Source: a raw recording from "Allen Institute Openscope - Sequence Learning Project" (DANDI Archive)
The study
Head-fixed mice on a running wheel passively watch three 2 s greyscale natural movie clips (A, B, C) while multi-plane two-photon imaging records four visual cortical areas at two depths each. Random-order sessions come before and after training sessions with the fixed order A-B-C.

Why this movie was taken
It is one of many recordings, not chosen for its content, and may be uneventful. It excerpts a training session (repeats 293-303 of 500, 29 min in, no earlier training on record). Male mouse 680787, 100 days old, Cux2-CreERT2;Camk2a-tTA;Ai93(TITL-GCaMP6f); primary visual cortex, 259 um deep. GCaMP6f in upper-layer excitatory neurons brightens when a cell fires. Left: fluorescence, fixed contrast. Right: same field as dF/F against each pixel's median in this clip, 0% black to +58% white, so steadily active cells may look dark there. Flickering speckle is noise. 142 frames over 59.26 s, about 0.42 s apart, each averaging 4 raw frames; smoothed; motion-corrected by the authors; 1.21 um pixels. Clips run back to back: A starts at -1.2, 4.8, 10.8 s and so on about every 6 s, B 2 s after each A, C 4 s after. The mouse runs throughout (3 s means 31-45 cm/s). Only one plane is shown; orientation may be rotated or mirrored.

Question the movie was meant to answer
Which cells change brightness, when, and does their activity bear any consistent relation to the clips or their fixed order?

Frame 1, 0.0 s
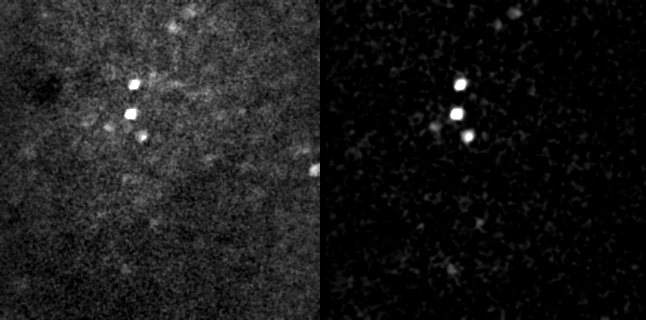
This is a sheet of upper-layer excitatory neurons in primary visual cortex, about 259 µm down. Such cells combine thalamic and local input with feedback and behavioural-state signals, and inhibition usually keeps their firing sparse. Spikes open calcium channels, and GCaMP6f binds the incoming calcium and brightens within tens to hundreds of milliseconds, then fades over several hundred more, so each flash reports a recent burst rather than single spikes. The recording asks whether particular cells follow clip A, B or C, or carry something about their order, which this mouse has already seen nearly 300 times in this session. Running is known to raise gain in mouse V1, so it could also drive activity here.

Now, about 1.2 s into clip A, a small group is firing: three neighbouring neurons stand far above their own medians, a fainter one lies beside them, and a few others rise weakly elsewhere. Most of the population is quiet or below detection. A cell at the field's edge is bright in raw fluorescence but shows no dF/F rise, consistent with steady activity or high resting indicator signal. The dark patch is probably a blood vessel. The trio may share a preference for A, but one frame cannot separate that from coincidence or running.

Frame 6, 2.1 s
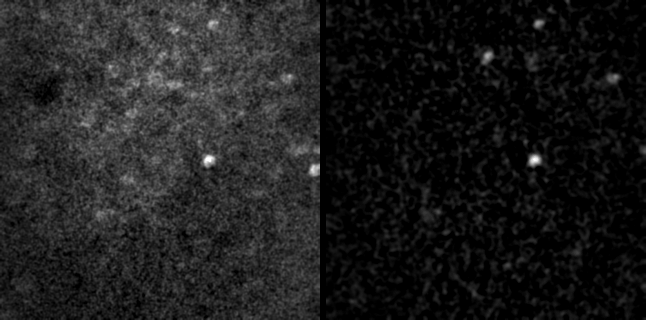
The active set turns over as clip A gives way to B at about 0.8 s. The trio probably stopped its burst before the changeover: all three are already dimmer at 0.4 s and two have nearly faded by 0.8 s, while the middle cell lingers to 1.3 s. That decay fits calcium being pumped out and GCaMP6f releasing it, with a larger burst or a few late spikes in the slowest cell. Another neuron flares briefly at 0.4 s, still within A.

Around B's onset a previously quiet neuron near the centre begins to brighten. It is strong at 1.3 s, weaker at 1.7 s and strong again at 2.1 s, suggesting two bursts, perhaps to different moments of the clip. A cell toward the field's edge joins at 1.3 s and then fades, and two weaker ones appear by 2.1 s. Different scenes probably drive different small groups, but the central cell's start is too close to the transition to assign to B from one pass.

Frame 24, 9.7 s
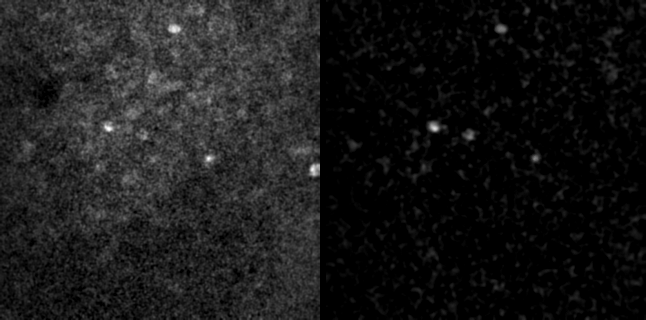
One neuron near the centre now behaves as a repeatedly active cell rather than one tuned to a clip. It stays above its median at every sampled moment through the rest of B, all of C, the next A and B, and into the following C. It peaks at 5.9 s, about 1.1 s into A, although it was quiet at nearly the same point of the previous A, so the earlier idea that its bursts marked moments of B looks weak. GCaMP6f decays too fast to bridge these seconds, so it must keep firing, probably through recurrent excitation or running-related drive. By 9.7 s it has waned.

The middle cell of the opening trio does keep time with A. It saturates the display at 5.9 s, 1.1 s into A, as it did 1.2 s into the previous A, then decays through B. A left-edge neuron rises at 6.3 s, about 1.5 s into A, as it did more weakly at 0.4 s. The middle cell's two trio partners stay quiet, so the three need not share one preference, and two passes could still match by chance.

Around them, other cells take turns. One at the upper edge bursts early in C and fades by 5.9 s. Several come up at 6.3 to 6.7 s, still in A, one toward the lower right joins early in B, most fall silent by 8.4 s, and a different pair is active in C.

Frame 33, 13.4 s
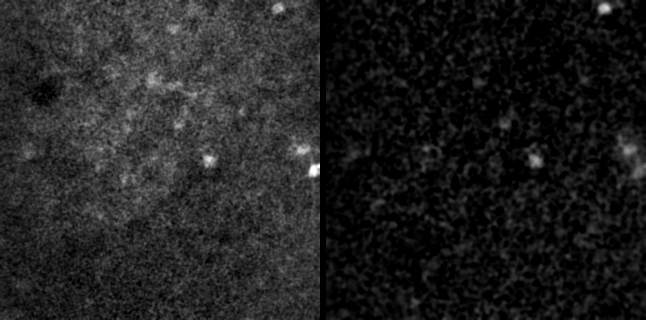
The network keeps passing activity among small, scattered groups, while two neurons again fire at their usual points of A. The middle trio neuron rises at 11.8 s, 1.0 s into A, for the third time in three passes, though more weakly. The left-edge neuron follows at 12.2 s, 1.4 s in, also for the third time. Such matched timing with changing strength suggests that a particular scene drives each cell while other inputs set its gain.

Other firing is less regular. A neuron left of centre, up since 9.2 s, fires hard again at 10.1 to 10.5 s, late in C, and its calcium signal decays into the new A. At least five dispersed cells are up together at 11.8 s, and most have faded by 12.2 s, consistent with brief bursts. A cell near the upper edge flares at 12.6 s, 1.8 s into A, as at 0.4 s, but it was also active 0.4 s into C at 9.2 s, so it is not exclusive to one clip.

The central cell drops out around 10.5 s, then returns at 11.8 s and 13.4 s. These times resemble its earlier activity about 1 s into A and 0.5 s into B, but its quiet first A argues against reliable locking.

Early in B, two neighbours at the field's edge also rise, including the previously steady one, though their soft outlines could partly reflect a focus shift.

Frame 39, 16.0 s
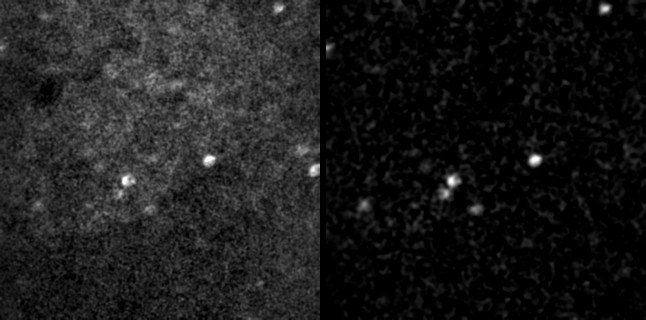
The network replaces one small active set with another across the B-to-C change at 14.8 s. Just before it, at 14.7 s, several scattered cells rise together. Most fade by 15.1 s, so they fired briefly late in B rather than in response to C. About 0.8 s into C, three close neighbours left of centre are bright. One has almost gone by 16.0 s, another dims, and the third brightens, so each probably follows its own spike train. That third cell also rose at 14.7 s, so it is not exclusive to C. Shared visual input or local excitation could align such neighbours, but one pass cannot show either.

The central cell is nearly quiet at 15.1 s, then climbs to a strong peak at 16.0 s. At a similar point in the previous C it had dropped out, which again argues against reliable clip locking. The upper-edge cell rises only modestly at 15.1 s, 0.3 s into C, but close to its phase in the previous C (0.4 s), a possible repeat. A separate neuron in the upper-right corner is much stronger. It first fired 0.6 s into B at 13.4 s and saturates the display at 15.6 s, so it must keep spiking across the change.

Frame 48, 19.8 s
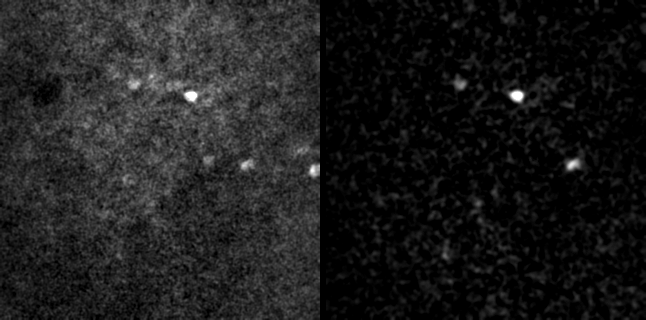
Firing moves to new cells across both clip changes, and the central neuron breaks its earlier pattern. It fades from its strong mid-C peak to near its median by 17.2 s, then stays there at 17.7 s (0.9 s into A) and 19.3 s (0.5 s into B), close to the phases when it was active in the previous cycle. For this cell, fluctuating local or state-related drive is a likelier guess than clip timing.

Two others behave differently. The middle trio neuron is up at 17.7 s, about 0.9 s into A, and the left-edge neuron at 18.5 s, 1.7 s in. Both have now fired at these points of A in four passes out of four, which is hard to put down to chance. The trio's upper neuron rises weakly beside the middle one.

A cell toward the upper right is already bright at A's onset, 16.8 s, because its burst began late in C. A neuron right of centre rises strongly by 18.5 s, late in A, and remains bright at 19.3 s before dimming, so its signal bridges the change to B through continued spiking or slow decay after a large, display-saturating burst. The above-centre neuron, modestly active in A at 17.7 s, flares at 19.8 s, 1 s into B, so it is not exclusive to either clip.

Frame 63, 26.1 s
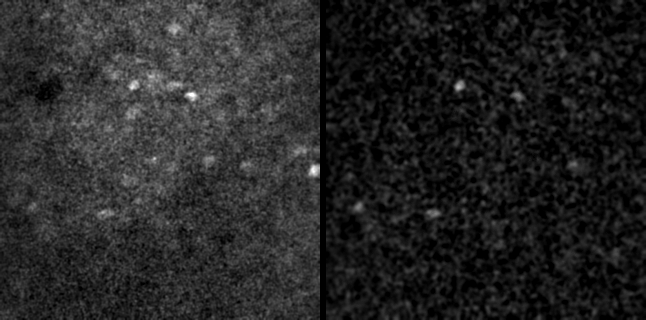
One neuron goes through a prolonged active episode while the cells around it fire briefly. The above-centre cell that flared at 19.8 s stays high through C and into A, dips to 22.3 s, recovers by 22.7 s, and nears its median by 25.2 s. The dip and recovery point to at least two bursts rather than slow calcium clearance. Because the episode crosses three clips, and the cell is only weak 1.3 s into the next B, recurrent or state-related drive is a better guess than tuning to one scene.

By contrast, the middle trio neuron fires strongly at 24.0 s, 1.2 s into A, and the left-edge neuron follows at 24.4 s. Each has now responded at its own point in all five As seen, so A, or its place in the loop, very probably drives both. A neuron at the upper edge fires with the middle cell at 24.0 s and has nearly lost its signal by 25.2 s.

The right-of-centre neuron flares again at 25.2 s, 0.4 s into B, near its phase at 19.3 s but without the late-A rise at 24.0 s. The upper trio neuron is active about 0.8 to 1.3 s into this B, as it was 1.0 s into the last. Both are candidate repeats, but two passes could match by chance.

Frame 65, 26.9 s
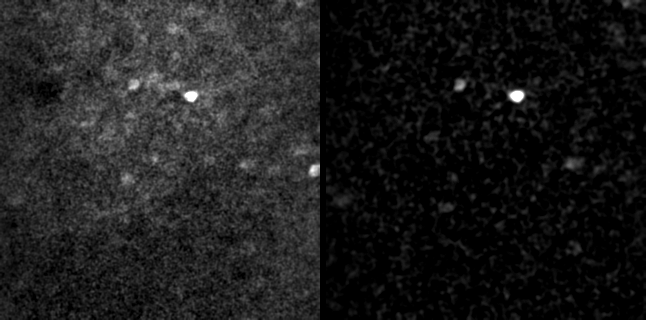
The above-centre neuron, which has just come out of its long episode, produces the interval's strongest event around the B-to-C change at 26.8 s. It is weakly above its median at 26.1 and 26.5 s, then saturates the display at 26.9 s, so a new burst has been added to low-level firing. Retinal-to-cortical delay, the indicator's rise time and frame averaging make a spike volley straddling the change or late in B about as likely as an onset response to C.

Around it, firing stays brief and scattered. Two lower-left cells are near their medians by 26.5 s, when another cell below and left of centre flares and then almost disappears within one sample, consistent with a small burst late in B. The upper trio neuron, to the strong cell's left, is active at 26.1 s, nearly missing at 26.5 s and back at 26.9 s. The edge cell and a steady cell nearby hold their brightness through the gap, so two separate bursts are likelier than a focus shift. None of these events alone shows reliable clip timing.

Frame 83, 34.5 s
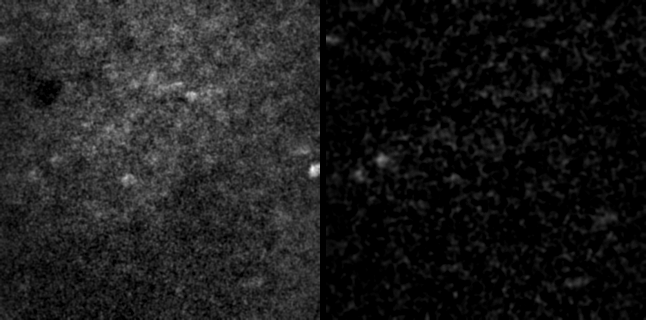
The upper trio neuron enters a run of repeated bursts while its neighbours fire briefly. It is absent at 28.2 s, begins to rise late in C, saturates the display at 29.4 s (0.6 s into A), is weak at 30.7 s, and is high again at 31.9 s in B and 32.8 to 33.2 s around the change to C before falling silent by 34.5 s. The rebounds require fresh spikes, and their spread across all three clips fits fluctuating recurrent drive better than tuning to one scene.

The above-centre neuron dims at 28.2 s, rebounds strongly at 28.6 to 29.0 s, and only then decays to a residue at 29.4 s. It stays near its median at 33.2 s, 0.4 s into the next C, so reliable locking to the B-to-C transition now looks unlikely.

The middle trio neuron again fires at its usual moment, saturating the display at 29.8 s, 1.0 s into A, and the left-edge neuron follows at 30.3 s, the sixth pass of six for each. An upper-edge neuron is also strong at 29.4 to 29.8 s, near its phase at 24.0 s. By 34.0 s the sheet is almost silent, and only two weak cells at the left appear at 34.5 s. Because the mouse keeps running, locomotion alone does not sustain firing in these cells.

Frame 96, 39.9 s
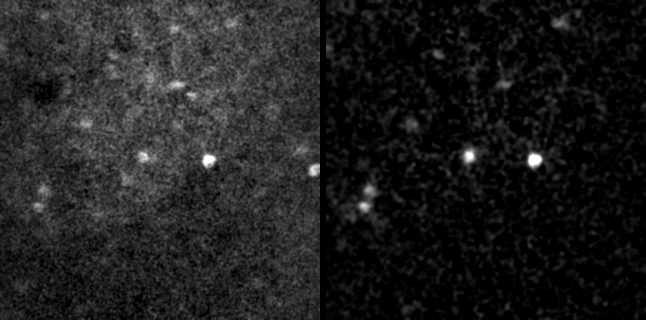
The network moves from near silence through one intense single-cell burst to a small group. The two weak cells left from late C have faded by 35.3 s, when only one small source is up below centre, 0.4 s into A. The middle trio neuron then saturates the display from 35.7 to 36.6 s. This is the seventh pass of seven in which it fires about 1 s into A, here almost alone, so neighbours need not be recruited for it to respond. A faint extension from its soma may be a proximal dendrite filling with calcium. Its signal is still falling at 37.0 s, just into B, and near its median by 38.2 s, so this is decay across the change rather than a response to B. The left-edge neuron rises weakly at 36.1 s.

B recruits other cells, including a strong one toward the upper edge at 37.4 s, 0.5 s in, that also fired 0.3 s into the previous B, and the below-centre one at 37.4 to 37.8 s. A different upper-edge cell fires just after C begins. By 39.9 s, 1.1 s into C, the central cell fires strongly again after a long quiet spell, with a neuron to its left and a neighbouring pair at the field's left. All were near their medians at 39.1 s, so their bursts began within C, but shared visual drive remains a guess from one pass.

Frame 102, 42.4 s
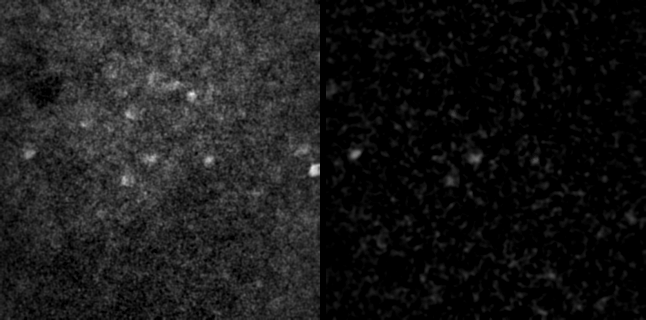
Activity passes through a relay of single neurons as C gives way to A at 40.8 s, and then nearly dies out. The left pair fades by the change, and the neuron left of the central cell dims to a trace by 41.2 s. The central cell stays strong through 40.8 s and falls to a trace only by 42.4 s. That is slow for GCaMP6f after one burst, so late spikes probably extend it, another long episode crossing a clip change.

The above-centre cell and an upper neighbour are already up at 40.8 s, too early to be answering A. The above-centre one keeps brightening to 41.6 s, so it probably fires again within A. Another neuron flares only at 41.2 s.

At 42.0 s, 1.2 s into A, the middle trio neuron is bright, weaker than in the last pass but at its usual point for the eighth time in eight. A neuron beside the faded one left of centre fires with it. The left-edge cell takes over at 42.4 s, 1.6 s into A, again at its usual point, while only a few faint cells remain. The two neurons thus keep their order, the middle trio cell first and the left-edge cell about 0.4 s later, even when the rest of the sheet is quiet.

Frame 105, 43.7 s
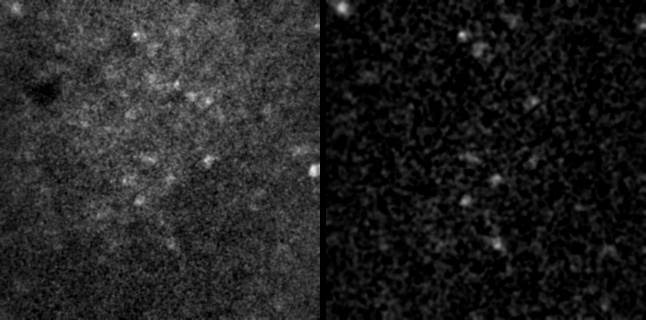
The network recruits a new, scattered set of neurons shortly after A gives way to B at 42.8 s. At 42.9 s, at the change itself, the neuron left of the central cell that fired late in A has brightened again. Visual delay and indicator rise time put those spikes late in A, and its signal then decays through B to a trace. The left-edge cell has already faded, consistent with one short burst.

At 43.3 s, about 0.4 s into B, two neurons fire at a familiar phase. An upper neuron is strong, as it was 0.3 to 0.5 s into the last two Bs, though a burst in C at 39.5 s means it is not selective for B. A lower-right cell flares for that single sample, as it did 0.3 to 0.5 s into B at 7.1, 19.3 and 31.1 s. A weaker cell joins close to the upper one, and a cell just below centre rises and persists.

Others come up only at 43.7 s, including one in the upper-left corner and the below-centre cell that was also active 0.6 to 1.0 s into the last three Bs. Recruitment is staggered rather than one synchronous volley. Successive scenes in B could drive these onsets in turn, with each cell failing on some passes.

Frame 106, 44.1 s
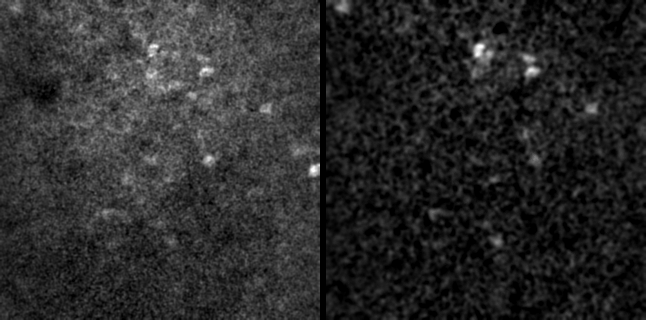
Late in B, about 1.3 s after its start, activity concentrates in two small clusters of upper-layer neurons. The upper neuron, already fading at 43.7 s, is now near its median, while its weaker neighbour jumps to saturate the display and a cell touching that one also rises. A second close pair, farther right, goes from near its median to bright within one sample, and a single neuron beyond it joins more weakly. The steady cells keep their positions, so a field shift is unlikely to have made these cells appear. The tissue between cells brightens by about 5% as well, the largest such rise so far, which suggests broad neuropil activity or stray screen light, too small to explain the cells.

The earlier B group is meanwhile switching off: one cell below centre has gone, another is a trace, and the lower and corner cells have dimmed, as expected when calcium clears after short bursts.

These onsets come well before C at 44.8 s, so its appearance cannot have caused them. A later scene in B, or local excitation shared by neighbours, could align them. One of the right-hand pair was also weakly up 1.2 s into B at 8.0 s, which favours the scene. Anticipation of C is possible but untestable here.

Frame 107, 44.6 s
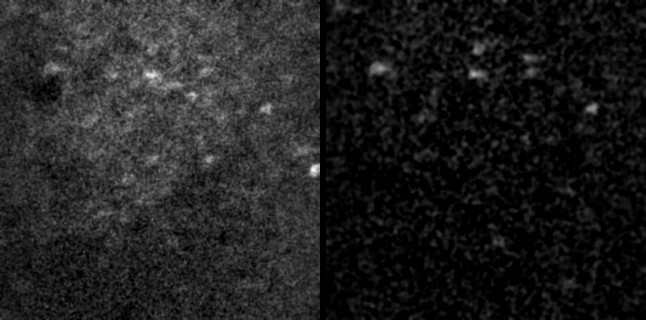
The two clusters are already breaking up, and two further neurons take over in the last fifth of a second or so of B. In the upper cluster, the neuron that saturated the display has dropped sharply and the cell touching it is nearly gone, while a neighbour just below, only a trace at 44.1 s, is now clearly active. Another neuron, beside the presumed vessel, goes from undetectable to bright. The right-hand pair dims together, as expected for GCaMP6f after a brief burst. The single neuron beyond it holds its brightness, so it has probably fired again.

Neighbours in the upper cluster thus peak one after another, which weakens the idea of one shared volley, although common drive could still reach them with different delays or strengths. C begins at 44.8 s, too late to account for the new onsets once visual delay is allowed for. They fit a late scene in B or ongoing local activity. The earlier B cells below centre and in the corner are now essentially silent.

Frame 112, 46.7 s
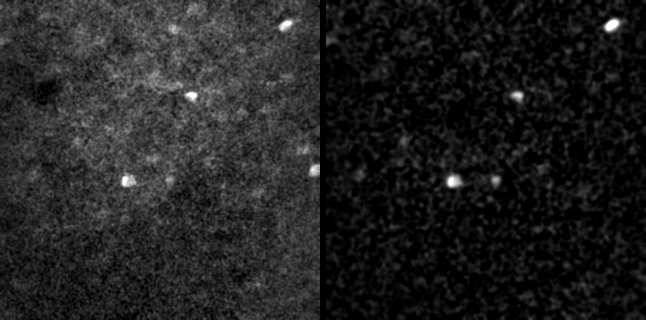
Through C the network quiets to a few active sites, then recruits a new group just before A. The upper-edge neuron is bright at 45.0 s, only 0.2 s into C, and decays to a trace by 46.2 s, so its burst began around the change and a visual response to C is barely early enough. This same cell fired within 0.4 s of C's onset at 9.2, 33.2 and 39.1 s, making it a repeat in some cycles but not all. A late scene in B could equally set that timing.

In the upper-right corner, a weak source grows from 45.0 s and saturates the display by 46.2 s. The bright part shifts by roughly a cell width while the edge cell stays put, so two touching neurons probably fire in succession. The neuron beyond the fading right-hand pair stays up until 45.8 s, crossing from B into C, which needs fresh spikes.

By 46.7 s, two neurons below centre and the above-centre cell are up; one of the two was already stirring at 46.2 s. A starts at 46.8 s, so a late scene in C or internal drive must explain them.

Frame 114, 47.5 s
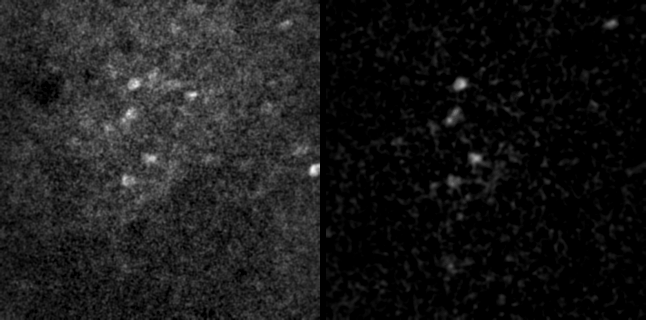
As C gives way to A at 46.8 s, activity passes from the late-C group to a new set of neurons left of centre. The corner cell falls from saturation at 46.7 s to a weak residue by 47.5 s. The left of the two neurons below centre fades more gradually, while the other is nearly gone by 47.1 s. The above-centre cell returns to its median within one sample but stays visible in raw fluorescence, so its late-C burst rode on steady activity or high resting signal.

At 47.1 s, 0.3 s into A, two adjacent neurons stir weakly. By 47.5 s they have faded or merged into a brighter patch that now reaches the middle trio neuron, which is just beginning to rise, as it was at this point of the previous A. The upper trio neuron above it and a neuron below are clearly active by then, so recruitment is staggered again. These onsets come late enough for A to have driven them, and their clustering could reflect shared input, but ongoing local activity fits too. Only the middle cell has risen here in every earlier A.

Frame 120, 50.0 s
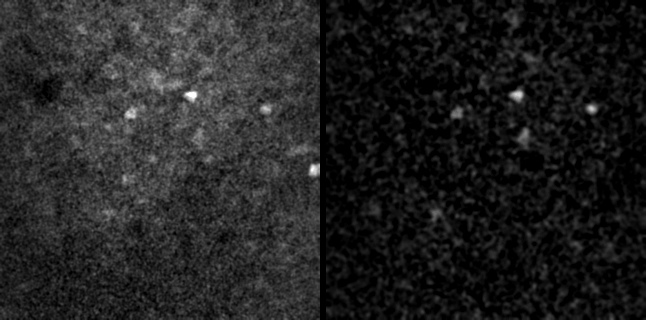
About 1.1 s into A, the upper and middle neurons of the opening trio fire hard enough to saturate the display, while the neurons active below them fall silent. The upper one is a trace by 48.3 s, so its burst was short. The middle one stays saturated at 48.3 s and is still visible at 50.0 s. It regains signal between 49.2 and 49.6 s, so a few later spikes in B probably extend its decay. It has now fired about 1 s into A in nine passes of nine, and the left-edge neuron follows at 48.3 s, also for the ninth time. This is dependable clip timing in both, whereas the upper trio cell joins in only some passes.

B, from 48.8 s, recruits neurons one by one. The lower-right cell flares at 49.2 s, 0.4 s in, as it did 0.3 to 0.5 s into four earlier Bs, so it is reliable in timing but often fails to fire. The below-centre cell follows at 49.6 s, also near its phase in earlier Bs. An upper-right cell remains active, already up at the change. By 50.0 s the above-centre neuron joins, but its late-C burst rules out exclusive B tuning.

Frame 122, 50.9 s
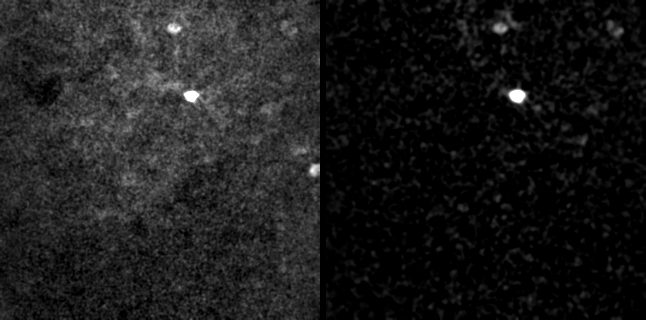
As B ends, the scattered group of upper-layer neurons shrinks to one dominant cell. The above-centre neuron saturates the display by 50.4 s and its bright patch is broader still at 50.9 s, so calcium is probably still being added by a sustained burst. Its drive began in B, well before C at 50.8 s. It is the cell that saturated at the B-to-C change at 26.9 s, but it was quiet at 33.2 s and also fired late in C, so any locking is unreliable.

Its partners fade within one or two samples, as expected after brief bursts.

The upper-edge neuron is newly active at 50.9 s, with a weaker source near the upper-right corner. The same upper-edge cell fired close to C's onset at 33.2, 39.1 and 45.0 s, so this is the fourth successive cycle with that timing. At 0.1 s into C or less, a late scene in B is likelier than C itself; anticipation remains a guess.

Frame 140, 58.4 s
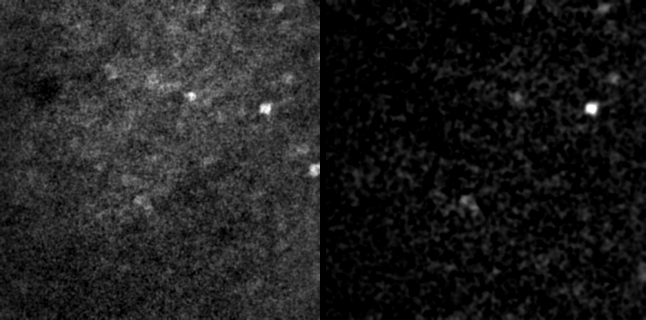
The above-centre neuron is in a prolonged firing episode. Still bright 1.3 s into C (52.1 s) and 0.6 s into A (53.4 s), it falls to near its median by 54.6 s. GCaMP6f should have faded well before 53.4 s, so fresh spikes across the C-to-A change are needed, and recurrent or state-related drive is likelier than tuning to one scene.

Within this A, the middle trio neuron fires strongly at 53.8 s, 1.0 s in, and the left-edge neuron at 54.2 s, 1.4 s in. Each has now done so in all ten As, the clearest stimulus timing in the sheet.

At 54.6 s, late in A, the upper-edge neuron saturates the display, then weakens through B; 0.4 s into C, at 57.2 s, it shows only a residue. Since it also fired late in A at 0.4, 12.6, 24.4 and 36.6 s, and near C's onset in other cycles, it seems to have two preferred moments of the loop and to use either one variably.

A neuron nearer the vessel peaks early in B, at 55.1 to 55.5 s, with the lower-right and below-centre cells again up at their B phases. The sheet is nearly silent by 57.2 s. Late in C, at 58.4 s, an upper-right neuron fires strongly, while the above-centre cell and a patch below centre rise weakly.

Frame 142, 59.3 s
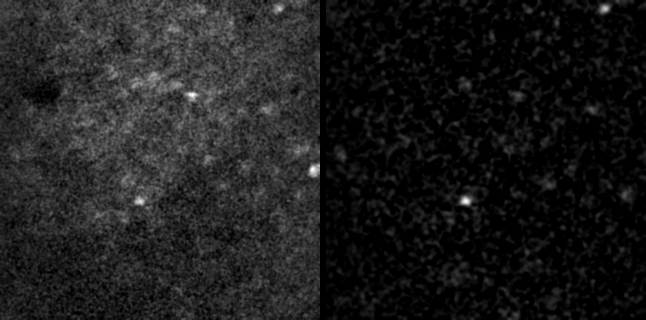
The network again hands activity between a few neurons as C gives way to A at 58.8 s. The upper-right neuron dims at once and is a trace by 59.3 s, so its burst ended in C. At the change, an upper-right corner cell jumps from weak to saturating, the above-centre cell strengthens and a cell right of centre flares for one sample. Visual delay makes late C or internal drive likelier than A for all three. The corner cell is not the one that fired before A at 46.7 s, which lies about 20 µm away, so only the above-centre cell links the two transitions.

Below centre, the weak patch nearly disappears, then its left neuron fires strongly 0.5 s into A. The gap implies fresh spikes, which A could have driven; this cell also fired 0.4 to 0.6 s into A at 29.4 and 35.3 s, as well as in B.

Over these ten repeats, sparse groups change from pass to pass, but not at random. The middle trio neuron fires about 1 s into every A and the left-edge neuron about 0.4 s later, ten times in ten. Other cells keep a fixed moment of B or C but skip many passes, and the central cell fires without regard to the clips. With the order always A-B-C, clip identity cannot be separated from position in the sequence.

